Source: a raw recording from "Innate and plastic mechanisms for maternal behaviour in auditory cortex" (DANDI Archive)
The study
Isolated mouse pups emit ultrasonic distress calls, and virgin females can learn to retrieve pups while co-housed with a mother and litter. The authors imaged calcium in excitatory or inhibitory neurons of female auditory cortex during tones, recorded pup calls and tempo-morphed calls, to ask how much call sensitivity is innate and how experience and oxytocin shape it.

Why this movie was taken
NV37 (C57BL/6) was imaged as a naive virgin, at first retrieval and 24 h later, with retrieval tested every 12 h; this is the 24 h session. Prototypical calls (with the most common interval between syllables) were played; the session name appears to list calls 71b, j6a and 61f. Sound times are not stored. One grey panel: in vivo two-photon imaging of a calcium indicator (type not recorded) in excitatory neurons; a cell brightens as calcium rises with firing. The clip lasts 59.14 s (232 frames, about 0.26 s apart), from raw frames 825-1058 of 1220. Running mean of 3 frames (0.8 s), slight smoothing, fixed contrast, gamma 0.7; motion and bleaching uncorrected. Scale unknown; the view may be rotated or mirrored.

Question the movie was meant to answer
Does fluorescence of individual excitatory neurons change during a period of prototypical call playback, and if so in which cells, when and for how long? Without sound times, no change can be tied to a particular call.

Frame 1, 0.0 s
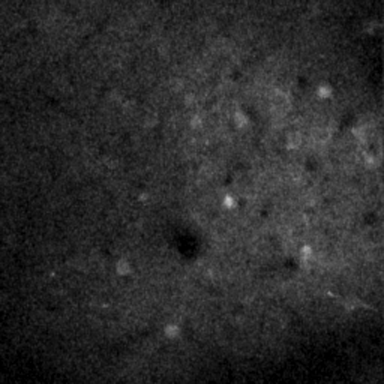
These are excitatory neurons in the auditory cortex of an awake or anaesthetised female mouse (state not given), 24 h after she first retrieved pups. When such a neuron spikes, voltage-gated channels admit calcium, which binds the indicator and brightens the soma; pumps and buffers then clear it, usually over about a second or more, so brief spikes appear as slower flashes. Auditory cortical neurons receive sound input through the thalamus and from neighbours, while local inhibition typically keeps responses sparse. The experiment asks which of these cells change activity during prototypical pup calls, against ongoing spontaneous firing.

At this moment the population looks mostly quiet. A handful of compact somata stand out from a dim haze of neuropil, the mesh of labelled dendrites and axons; the brightest lies a short way from the large dark gap, probably a blood vessel cut across, which holds no indicator. A few fainter cells look ring-like, as expected when indicator fills cytoplasm but not the nucleus, and one thin process, probably a dendrite, runs through the plane. A single frame cannot separate current firing from high resting calcium or strong indicator expression, so the bright cells are not yet evidence of a response; only rises and decays over time will show that.

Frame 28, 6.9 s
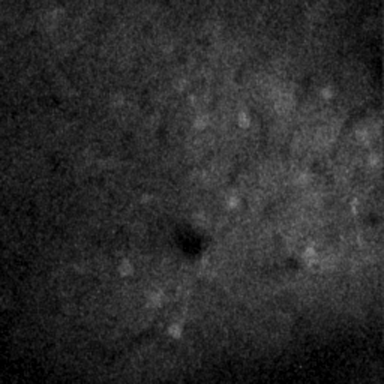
Individual neurons fire briefly and at different times, while most of the population stays near baseline. By 4.6 s a previously invisible cell, on the far side of the vessel from the brightest soma, lights up as a ring with a thin process attached; the process is gone within half a second and the soma fades over about one and a half. Its neighbours barely change, so a short spike burst is more likely than a focus shift, although the tissue begins to slide slightly around then; calcium probably entered the dendrite as spikes spread back from the soma. A separate thin process lights up from about 5.4 s, and by 6.1 s a diffuse soma brightens near the lowest bright cell, joined by a faint strand by 6.9 s.

The process noted at the start fades within about a second, so it was probably a decaying transient. The brightest soma loses about a third of its signal by 3.6 s, while the tissue holds still and the lowest bright cell stays level, so it was probably clearing calcium from firing before the clip began. Calls or spontaneous firing could drive the flashes.

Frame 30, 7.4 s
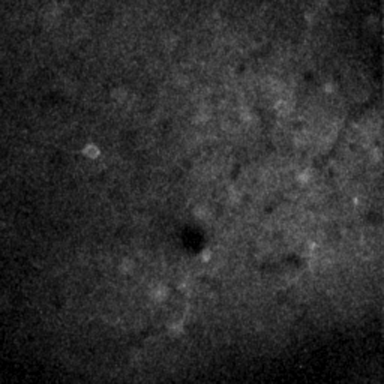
The tissue itself moves through the imaging plane in these 0.5 s, so most of this change is not firing. The whole field slides sideways by about a third of a soma's width, and several structures swap together: the soma beside the vessel that was brightest at the start nearly disappears, the lowest bright cell dims while its attached strand stays visible, a small bright profile appears against the vessel edge, and dark gaps, perhaps small vessels, change outline. Calcium clearance would not redraw indicator-free gaps, whereas brain displacement, perhaps from the animal moving or breathing, would.

A neuron well away from the vessel appears as a sharp ring with a thin process, faint at 7.2 s and clear at 7.4 s. Spikes may have raised its calcium, but its timing leaves entry into the plane as an alternative. It is not the ring-shaped cell seen at 4.6 s, which lay several soma widths closer to the vessel, so it says nothing about that earlier flash. No call response can be inferred here.

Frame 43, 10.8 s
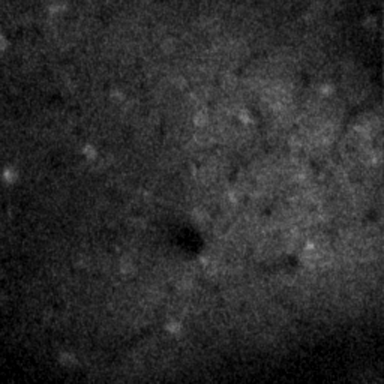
Several neurons toward one side of the field fire within about two seconds of the tissue movement. The ring-shaped neuron away from the vessel brightens sharply by 7.9 s together with a long, thin process. The process has lost over half its signal by 8.7 s, when the soma still keeps about three quarters, and the soma then dims steadily through 10.8 s. A fast rise with slow decay fits calcium entering during spikes and being cleared, and the thin process, probably a dendrite, may clear faster because of its high surface-to-volume ratio. This makes firing likelier than I allowed at 7.4 s.

Others follow in turn. A ring-shaped soma at the lower margin rises from 7.9 s and peaks at 8.7–9.2 s. A soma at the far margin lights up with its own process and peaks near 9.2 s, beside another, cut by the field edge, that stays bright from 9.0 to 10.2 s. A soma at the margin nearest the burst cell emerges by 9.0 s and keeps rising. The tissue is by then sliding back, which should carry the last two out of view rather than in, so firing explains them better than movement. An arousal or body movement could link the displacement and the activity, but that is a guess. None can be tied to a call.

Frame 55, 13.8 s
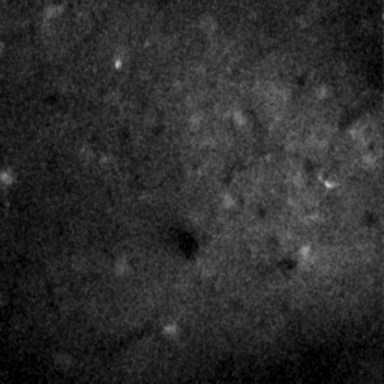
Two small structures far apart brighten almost together at the end of an otherwise quiet interval. Between 13.3 and 13.8 s, a short, bent process lights up in the neuropil on the side of the vessel away from the earlier burst cell, and a compact spot appears beyond that burst cell. The process looks like a dendritic branch point, so calcium probably entered the dendrite during spikes or strong local input. The spot is smaller than most somata here and may be a dendrite cut across or the edge of a soma. Nearby somata and vessels shift slightly sideways but keep their contrast, which favours activity over refocusing without excluding it. Shared input, coincidence or movement could explain the timing; a call cannot be assigned.

Earlier, a thin process glows weakly from about 12.3 to 13.3 s. The burst cell keeps fading and is barely visible by 12.8 s, which fits continued calcium clearance, while the soma at the margin nearest it remains bright.

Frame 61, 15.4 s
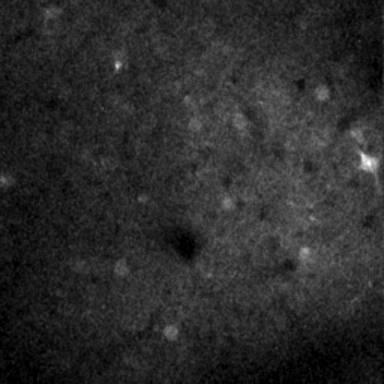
A neuron at the field margin, beyond the bent process, probably begins a strong spike burst. Its soma was already faintly visible at 13.8 s, brightens slightly by 14.8 s and clearly by 15.1 s, and far outshines every other cell by 15.4 s, when tapering processes stand out from opposite ends. This angular shape suggests a pyramidal neuron, with calcium entering both soma and proximal dendrites as spikes spread. A few other somata sharpen slightly, so the plane may have shifted a little, but they brighten far less, which makes firing the likelier main cause. Frame averaging smears the exact onset.

The bent process peaks around 14.1 s and is nearly gone by 15.1 s, consistent with calcium clearance from a thin dendrite. It fades while the marginal soma rises, so it probably belongs to another cell. The compact spot peaks with it, at about 14.3 s, and loses roughly 40% of its signal by 15.4 s, with a dimmer rounded halo beside it that could be its own soma. A slower decay is expected of a thicker structure, so the two could still share one brief event. Neither signal can be linked to a call.

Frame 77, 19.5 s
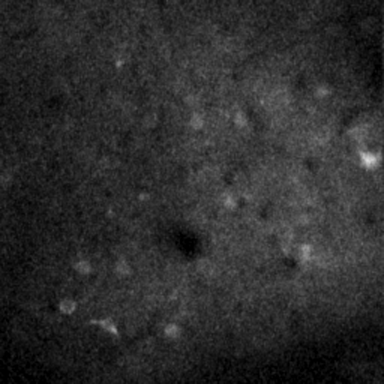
The pyramidal-shaped neuron at the margin keeps its calcium high for over three seconds, probably by firing again rather than only clearing slowly. Its soma stays near display saturation from 15.6 to 18.7 s, but its lower process loses more than half its signal by 17.2 s and nearly regains its peak by 17.9 s, while the tissue holds still. By 19.5 s the soma has dimmed and that process has almost vanished; the field shifts slightly at about 19 s, so refocusing may add to the fall.

Other cells fire in the same few seconds. The compact spot of 13.8 s, half faded by 16.1 s, brightens again to near its first peak at 17.2 s. A soma beyond the large vessel rises from 16.1 s, holds a plateau from 16.6 to 17.9 s and then fades, while the soma beside it barely changes, which favours firing in one cell. Two tiny puncta far from it appear at 16.4 s and decay over about two seconds, perhaps local calcium in thin neurites.

Between 19.2 and 19.5 s, an angular, tapering profile and a ring-shaped soma appear in turn near the lowest bright soma. They may be firing, but their arrival during the shift makes movement into focus just as plausible. No call response can be assigned.

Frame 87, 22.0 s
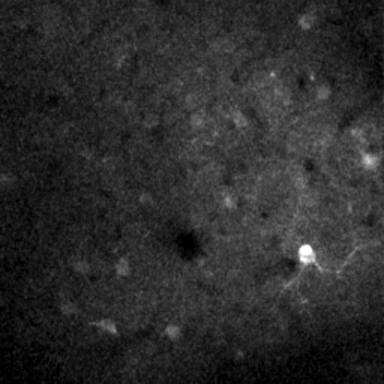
A neuron next to a small dark gap, between the large vessel and the still-fading marginal pyramidal cell, probably fires a strong spike burst. Its soma was already faintly visible, brightens slightly by 21.5 s and becomes the brightest in the field by 22.0 s, when two thin processes light up, one of them long and bent. Calcium rising in soma and neurites together, while nearby cells and gaps barely change, fits spikes spreading into dendrites far better than refocusing. The soma looks two-lobed, so a second, overlapping cell is possible.

Before this, two swellings joined by a thin strand light up nearby by 20.0 s, peak near 20.2 s and fade by 22.0 s. They lie where the thin process lit up at 5.6–6.7 s, so the same beaded neurite has probably been active twice. The ring-shaped cell near the lowest bright soma brightens at 19.7–20.2 s with a short process, then loses most of its signal by 22.0 s while its angular neighbour fades more slowly, making firing likelier than I allowed at 19.5 s. A soma near the far margin rises by 20.5 s, peaks at 20.7 s and loses about a third of its signal by 22.0 s, as expected from a brief burst. None can be tied to a call.

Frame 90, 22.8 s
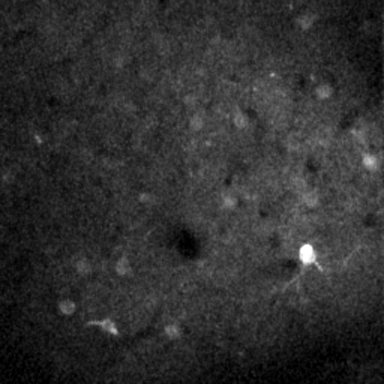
The neuron beside the small dark gap keeps its calcium high, so firing has probably continued or the initial burst is clearing slowly. By 22.3 s its two lobes look nearly merged, and at 22.8 s the soma is a single bright oval. That fits one cell filling with calcium, although display saturation could hide a boundary with a second. Its long, bent neurite fades by 22.8 s: the stump at the soma stays bright, the middle stretch is nearly lost and the far stretch is faint. Faster clearance from a thin process could explain this.

Near the lowest bright soma, the round cell and its angular neighbour probably fire a second time. The round cell changes from a diffuse patch into a crisp, faintly ring-like soma and roughly doubles in brightness from 22.3 s, while the angular cell and its process rise by about half. The tissue holds still over these frames, and the nearby lowest soma and the soma across the vessel stay level, so shared refocusing is unlikely. That they also appeared within half a second of each other near 19.5 s suggests a common input, or coincidence. A small spot at the far margin, clear only at 22.8 s, may be a neurite.

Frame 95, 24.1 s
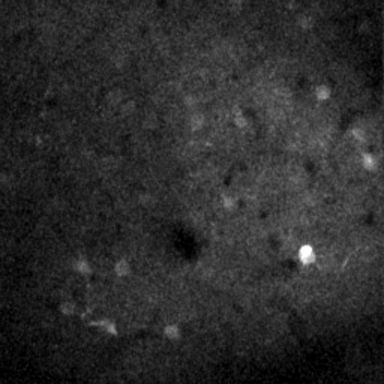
The bright neuron beside the small dark gap is probably clearing calcium, with its fine processes emptying before its soma. The thin process running past the gap fades steadily and is lost by 24.1 s, and the stump nearly follows, while the soma stays very bright, partly because display saturation hides its fall. Its lower part dims first, making two lobes visible again, so the single oval at 22.8 s was weak evidence for one cell: saturation may have hidden two overlapping cells or one unevenly filled soma.

The far stretch of the bent neurite instead brightens again from 23.0 to 23.6 s, then fades. Simple clearance would not produce that, and the tissue holds still meanwhile, so it probably belongs to another cell or takes up calcium locally.

Near the lowest bright soma, the ring cell and its angular neighbour peak at about 23.0 s and then dim together, as expected when calcium clears after a shared or coincident burst. A beaded profile lights up between them from 23.0 s and fades by 24.3 s, perhaps a neurite of one of them. The soma beyond the large vessel, which fired at 16 s, brightens again by 23.6–24.1 s. Its rise while those two fall suggests separate firing rather than a change of plane.

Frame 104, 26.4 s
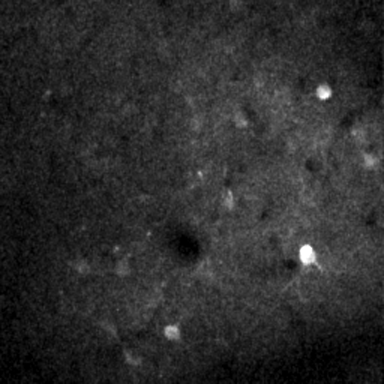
The neuron beside the small dark gap probably fires again before its calcium has fully cleared. Its soma shrinks to a smaller bright core by 25.1–25.9 s, then fills out by 26.1 s and is brighter still at 26.4 s, when the stump and a second thin process stand out. Soma and neurites rising together fit renewed spikes reaching dendrites.

A round soma far from the large vessel rises from about 24 s, most steeply between 24.6 and 25.3 s, and stays high, so it has probably fired a strong burst. By 26.4 s the lowest bright soma is also rising steeply.

Smaller changes accompany these. The angular cell near the lowest bright soma fades steadily, as expected from clearance, while a soma beyond it appears at 25.6 s and peaks near 26.1 s. A thin bright strand lights up across the diffuse soma between the large vessel and its nearest small gap from 25.6 s, and scattered puncta appear, probably active neurites. A slight local shift could add to these arrivals, but the large vessel and lasting gaps keep their places, so activity is the simpler explanation. The marginal soma with a straight process brightens a little at 24.6 s, then fades. No call can be assigned.

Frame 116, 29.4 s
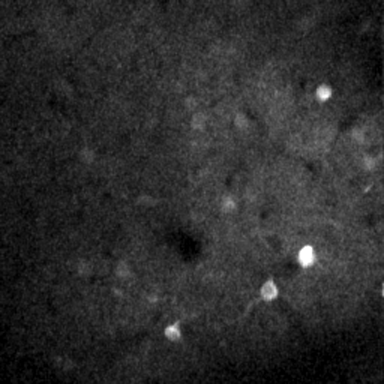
A neuron between the bright cell beside the small dark gap and the lowest bright soma probably starts firing at the end of this interval. Its soma is undetectable at 28.4 s, a faint ring at 28.9 s and a clear one with a dark nuclear centre by 29.4 s, when a thin process stands out on the side toward the lowest soma. Calcium rising in soma and neurite fits spikes spreading into a dendrite. The tissue slides slightly around 29.4 s, so movement may sharpen the cell, but its rise begins before that. A cell cut by the field margin beyond the gap cell brightens over the same second. The round soma far from the vessel, fading until 28.4 s, climbs back almost to its first peak by 29.2 s, so it too has probably fired again. Three cells rising together could share an input, or coincide.

Earlier, the lowest soma brightens with its short process by 26.9 s, stays saturated to about 28.4 s, then dims, suggesting a separate burst. Beads along that process and nearby puncta peak around 28.4 s, perhaps local dendritic calcium.

The cell beside the gap remains near display saturation while its fine processes fade, consistent with faster clearance there. No call can be assigned.

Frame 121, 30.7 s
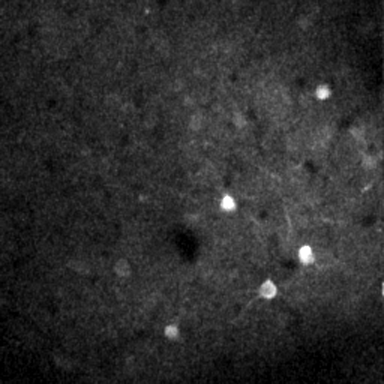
A neuron close to the large vessel, on the side away from the lowest bright soma, probably fires a strong spike burst. Its soma is dim and steady until 30.0 s, rises slightly at 30.2 s, then steeply to near display saturation by 30.7 s. The vessel and most other somata change little, so calcium entry during spikes explains this rise better than refocusing; frame averaging stretches the onset.

Fine neurite segments between this cell and the one beside the small dark gap emerge by 30.5–30.7 s. They could be its dendrites, but the plane also shifts: the ring cell's thin process nearly disappears at 30.0 s and returns by 30.5 s while its soma stays bright, which simple clearance would not produce.

The cell beside the gap dims in its lower part, exposing two lobes again and suggesting partial clearance. The lowest soma dims and loses its short process, through clearance, defocus or both. No call can be assigned.

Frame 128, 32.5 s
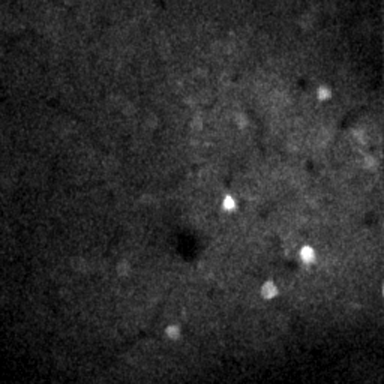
The population starts no new clear burst; calcium is probably clearing from recently active neurons. The neuron close to the large vessel keeps a near-saturated core, but its bright area narrows from about 32.0 s. That fits slow clearance after the burst at 30.7 s, although saturation hides how far its calcium has fallen.

The ring cell clears visibly. It peaks at 31.0 s, its thin processes weaken by 31.2 s and are lost by about 31.7 s, and its soma then dims to a mottled disc, about a fifth below its peak in display brightness by 32.5 s. Processes emptying before the soma repeats what the cell beside the gap did. The fainter nuclear outline could come from a slight shift in depth, but the large vessel and lasting dark gaps keep their places and contrast, so clearance is the better explanation for most of the change. The round distant soma and the cell cut by the field margin dim over the same seconds.

The fine neurites between the two brightest cells also vanish by 31.7 s, so their origin stays unresolved. A faint curved profile appears beside the gap cell. No call can be assigned.

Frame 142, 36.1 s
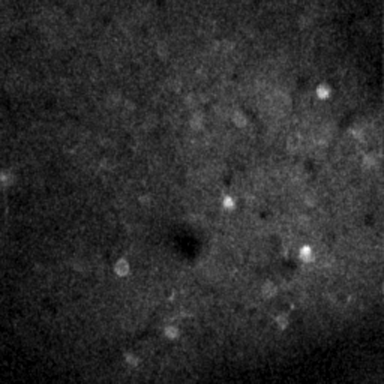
The round soma far from the large vessel probably fires a third burst: after fading until 32.8 s it brightens by about half in display terms to a peak near 33.7 s, then declines. Calcium meanwhile keeps clearing from three neurons that fired earlier. The ring cell fades steadily to a faint disc, and the neuron close to the large vessel and the one beside the small dark gap shrink to smaller cores, falling out of saturation more slowly.

A neuron on the opposite side of the vessel, faint until 34.3 s, becomes a crisp ring with a dark nuclear centre by 34.8 s, then softens and dims slightly. Because nearby somata change little over that half second, a spike burst is likely, though a small shift near 35.3 s may contribute to the softening. A soma beyond the lowest bright cell, in the place where one appeared at 26 s, emerges again by 33.8 s, peaks near 34.3 s and fades, a second brief burst.

By 36.1 s, beaded neurites and an angular profile beyond the ring cell stand out. A spot with a thin process brightens at the margin where a soma glowed from 9 s, so that cell has probably fired again. No call can be assigned.

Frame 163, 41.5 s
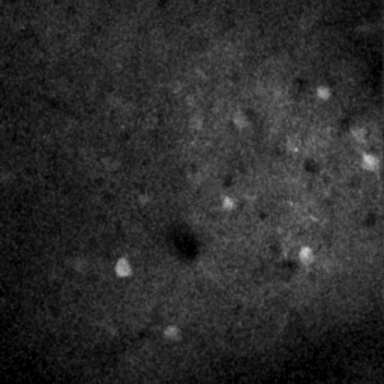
Two neurons raise their calcium while the cells that fired earlier keep clearing theirs. The soma across the large vessel goes from a dim ring at 36.1 s to a bright one by 37.1 s, with a thin process standing out from its tip. It sags slightly by 38.7 s, rises again to 40.7 s and is still high at 41.5 s. Two rises in a soma of nearly constant size, while the vessel and gaps hold still, fit repeated spike bursts. Its dark nuclear centre becomes harder to see as it brightens, perhaps because glow from the rest of the cell fills in.

The pyramidal-shaped neuron of 15 s, recognisable by its place at the margin beyond the gap cell, brightens in uneven steps, near 37.9, 39.9 and again at 41.5 s, when it is brightest and still rising. Repeated spikes could build calcium this way.

The gap cell, its neighbour near the vessel and the round distant soma dim gradually, as expected from slow clearance. The angular cell near the lowest bright soma, active at 20 and 23 s, glows weakly near 38.1 s. A tiny punctum on a soma inward from the marginal neuron lights up at 39.9–41.0 s and fades, perhaps local neurite calcium. No call can be assigned.

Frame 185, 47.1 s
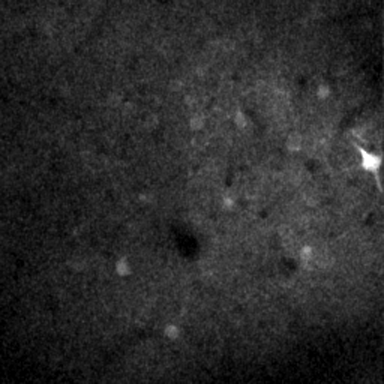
The pyramidal-shaped neuron at the margin fires two more bursts, about 27 and 32 s after its first. The rise begun at 41.5 s takes it to just below display saturation by 42.0–42.2 s, with its tapering processes visible, and it then declines to a plateau by about 45 s. From 46.6 s it climbs again, and by 47.1 s the soma is saturated and processes stand out from opposite ends. The same shape at the same place makes it the neuron of 15 s. Neighbouring somata and dark gaps change little during this last rise, so spikes carrying calcium into soma and proximal dendrites explain it far better than refocusing.

The rest of the population quiets. The soma across the large vessel dims and its bright area shrinks, while other previously active somata fade more gradually, as expected from clearance without strong new firing. The punctum inward from the marginal neuron glows again from 42.0 to 42.8 s, and short neurite segments brighten with it and vanish by 43.3 s, probably through brief local calcium. This neuron's recurrence could be spontaneous or sound-driven; no call can be assigned.

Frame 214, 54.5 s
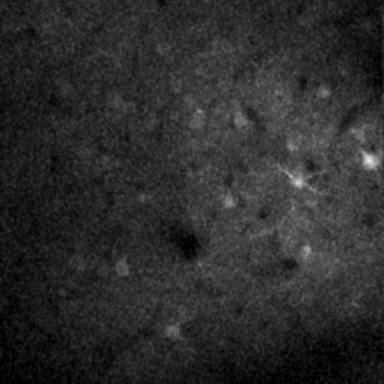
The star-shaped neuron beside a small dark gap, inward from the marginal pyramidal cell, probably fires a spike burst at the end of this interval. It is undetectable until 53.8 s, faint at 54.0 s, and by 54.5 s its small soma and several radiating processes are bright together. Nearby somata and dark gaps change much less, so spikes spreading into the dendrites explain this better than refocusing. Fainter neurite segments farther out could be its branches or belong to other cells. At 49.4–50.2 s, a V-shaped neurite and a separate strand briefly lit up in the same neighbourhood without a soma, perhaps local dendritic calcium or a partial view of this cell.

The marginal neuron's lower process fades from about 49.2 s and has lost half its signal by 49.7 s, but its soma stays saturated until about 52.5 s before dimming. That resembles its first event: sustained firing, then clearance, apparently faster in the thin dendrite, although saturation hides the soma's early fall. The punctum on the dim soma inward from it lights up again from 50.7 to 52.0 s, its brightest appearance so far, with no matching flash in that soma. Another punctum, far from these cells, flashes near 49.7 s. Other previously active somata remain dim. No call can be assigned.

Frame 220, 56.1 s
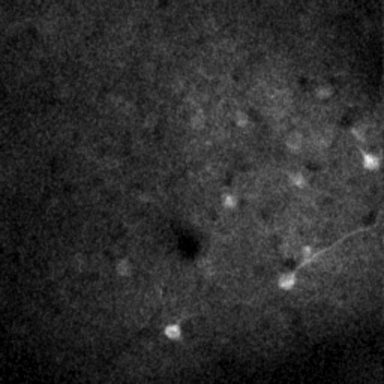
Two neurons probably fire spike bursts about half a second apart. The first, a cell not visible at 54.5 s, lies against a small dark gap: a faint arc of its soma appears by 55.0 s, a long, smooth process joins it by 55.3 s, and both peak near 55.8 s. Their joint rise fits spikes spreading from the soma into what is probably an apical dendrite. The gap itself becomes more compact meanwhile, so movement into focus may contribute. The second is the lowest bright soma, which burst before at 26.9 s: steady until 55.3 s, it begins rising at 55.6 s and by 56.1 s is bright, with a thin process. Its stable outline makes firing the stronger explanation, and its second burst comes about 29 s after its first.

The star-shaped neuron loses its processes while its soma dims more slowly, as expected from calcium clearance. The fainter segments beyond it vanish by about 55.3 s, which is compatible with their being its branches. The marginal neuron stays bright. The staggered onsets could reflect shared input or coincidence; no call can be assigned.

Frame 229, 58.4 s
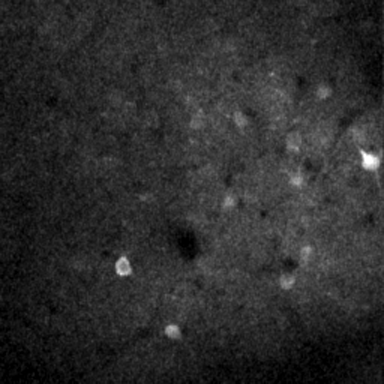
Two neurons probably fire at the end of this interval as two recent bursts clear. The soma across the large vessel, dim and steady until about 57.6 s, becomes a crisp, bright ring with a dark nuclear centre by 58.4 s. The nearby vessel and somata change little, so calcium entering the cytoplasm during spikes explains it best, though its sharper outline and a small dark gap that has emerged elsewhere allow some refocusing. The marginal pyramidal neuron, at its dimmest near 57.0 s, brightens quickly from 57.3 s and is near saturation by 57.9 s, its lower process visible again by 58.4 s. Soma and dendrite rising together suggest renewed firing before its calcium had cleared from the burst at 47 s.

The cell with the long process loses about four fifths of the process signal by 56.6 s, when its soma still keeps three quarters and is not saturated; this is good evidence that signal falls faster in the thin dendrite. The lowest bright soma peaks near 56.3 s, dims more slowly and loses its process. The star-shaped cell's soma brightens slightly near 57.1 s. A separate neurite lights up from 56.8 s, peaks near 57.1–57.3 s and is gone by 58.4 s, perhaps local calcium or a brief entry into the plane. No call can be assigned.

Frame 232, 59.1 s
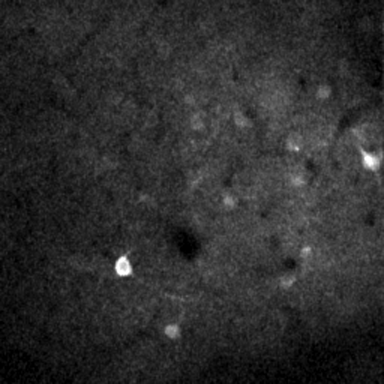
The neuron across the large vessel probably keeps firing as the clip ends. Its soma climbs from a bright ring to near saturation by 58.9 s, and a thin process stands out from its tip by 59.1 s. Because its size and dimmer nuclear centre stay nearly constant and the vessel barely changes, calcium entry spreading into a dendrite now outweighs the refocusing I allowed at 58.4 s.

The marginal pyramidal neuron stays near saturation while its lower process fades, perhaps early clearance. The punctum on the dim soma inward from it brightens once more from 58.6 s, its fourth appearance after 40, 42 and 51 s; such recurrence at one place favours repeated local calcium in a neurite over chance movement. A faint neurite also appears between the vessel and the lowest soma, through local calcium or a small shift. The lowest soma and the cell with the long process keep clearing.

Over the clip, about twenty neurons brighten clearly, at different times and several of them repeatedly, with signals lasting from about one second to well over ten. Without sound times, neither call responses nor spontaneous firing can be assigned.

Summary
Excitatory neurons of auditory cortex combine sound-driven, local and internal inputs. When they spike, calcium enters and the indicator brightens, then slowly dims as calcium is cleared. Here about twenty neurons fired at different times while most of the population stayed dim. Several neurons on one side lit up in turn from 7.9 to 9.2 s, just after the tissue moved. The marginal pyramidal-shaped neuron burst at 15.4 s, probably again at 17.9 s, then at 42.0, 46.9 and 57.6 s. The neuron beside the small dark gap burst at 22.0 and again at 26.4 s, remaining elevated for many seconds. The round soma far from the vessel rose three times, near 25, 29 and 33.5 s. The lowest bright soma burst at 26.9 and 56.1 s. The neuron near the large vessel rose at 30.5 s. The cell across that vessel fired at 34.8 s, was bright from 37 to 41.5 s, and climbed to near saturation by 58.9 s. Several neurons lit processes with their somata, consistent with spikes spreading into dendrites. The tissue shifted clearly at 7.2–7.7 s and slightly near 13–14, 19 and 29.5 s, so some appearances then may be refocusing; for most of the rest it held still.

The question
The movie answers this partly. Individual neurons clearly change fluorescence. The best cases are the marginal pyramidal neuron (15.4, 42.0, 46.9 and 57.6 s), the cell beside the small gap (22.0 s), the round distant soma (25, 29 and 33.5 s), the lowest bright soma (26.9 and 56.1 s), the cell near the large vessel (30.5 s) and the cell across that vessel (37 and 58–59 s), because they rise while nearby cells and vessels change little. Signals last from about one second to well over ten, but saturation and overlapping bursts make durations approximate. Weak cells, and those appearing during tissue shifts, remain uncertain. Whether calls drove any change is not answered: without sound times or a silent comparison, evoked and spontaneous firing look alike. An earlier recording of this mouse, before any pup contact, shows what appears to be the same field with similarly scattered bright cells, including ones at the places of the across-vessel and angular cells. Such firing therefore did not need pup experience, but calls were played then too, so it is not a silent control.

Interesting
1. Thin processes often fade before their somata. The clearest case is the cell with the long process, whose process lost about four fifths of its signal by 56.6 s while its unsaturated soma kept three quarters. The cases at 24.1 and 49.7 s agree, although display saturation hid part of the soma's fall. Dendrites may clear calcium faster because of their high surface-to-volume ratio, as modelled for spines against their parent dendrites (PMC2034355). I am fairly confident the difference is real, less so of its cause. Fast volumetric imaging with a calcium-insensitive second fluorophore would test it.

2. The marginal pyramidal neuron fires strongly and repeatedly while many neighbours stay dim. It could be intrinsically excitable, receive unusually strong input or prefer some calls; in mice trained on a sound, about 5% of layer 2/3 auditory neurons fire prolonged bursts to it (PMC7459331). Its recurrence is very likely real; its cause is unknown. Sound-aligned repeats, silent periods and targeted electrical recording would separate these options.

3. A punctum on or over a dim soma inward from that neuron lights up four times, near 40.4, 42.3, 51.4 and 58.9 s, for roughly a second each in the first three, while the soma shows no matching flash. Because the tissue hardly moved at the first three, local calcium in a crossing neurite is likelier than a granule drifting through focus. I am moderately confident. Imaging at a calcium-insensitive wavelength, with z-stacks and higher resolution, would help decide.

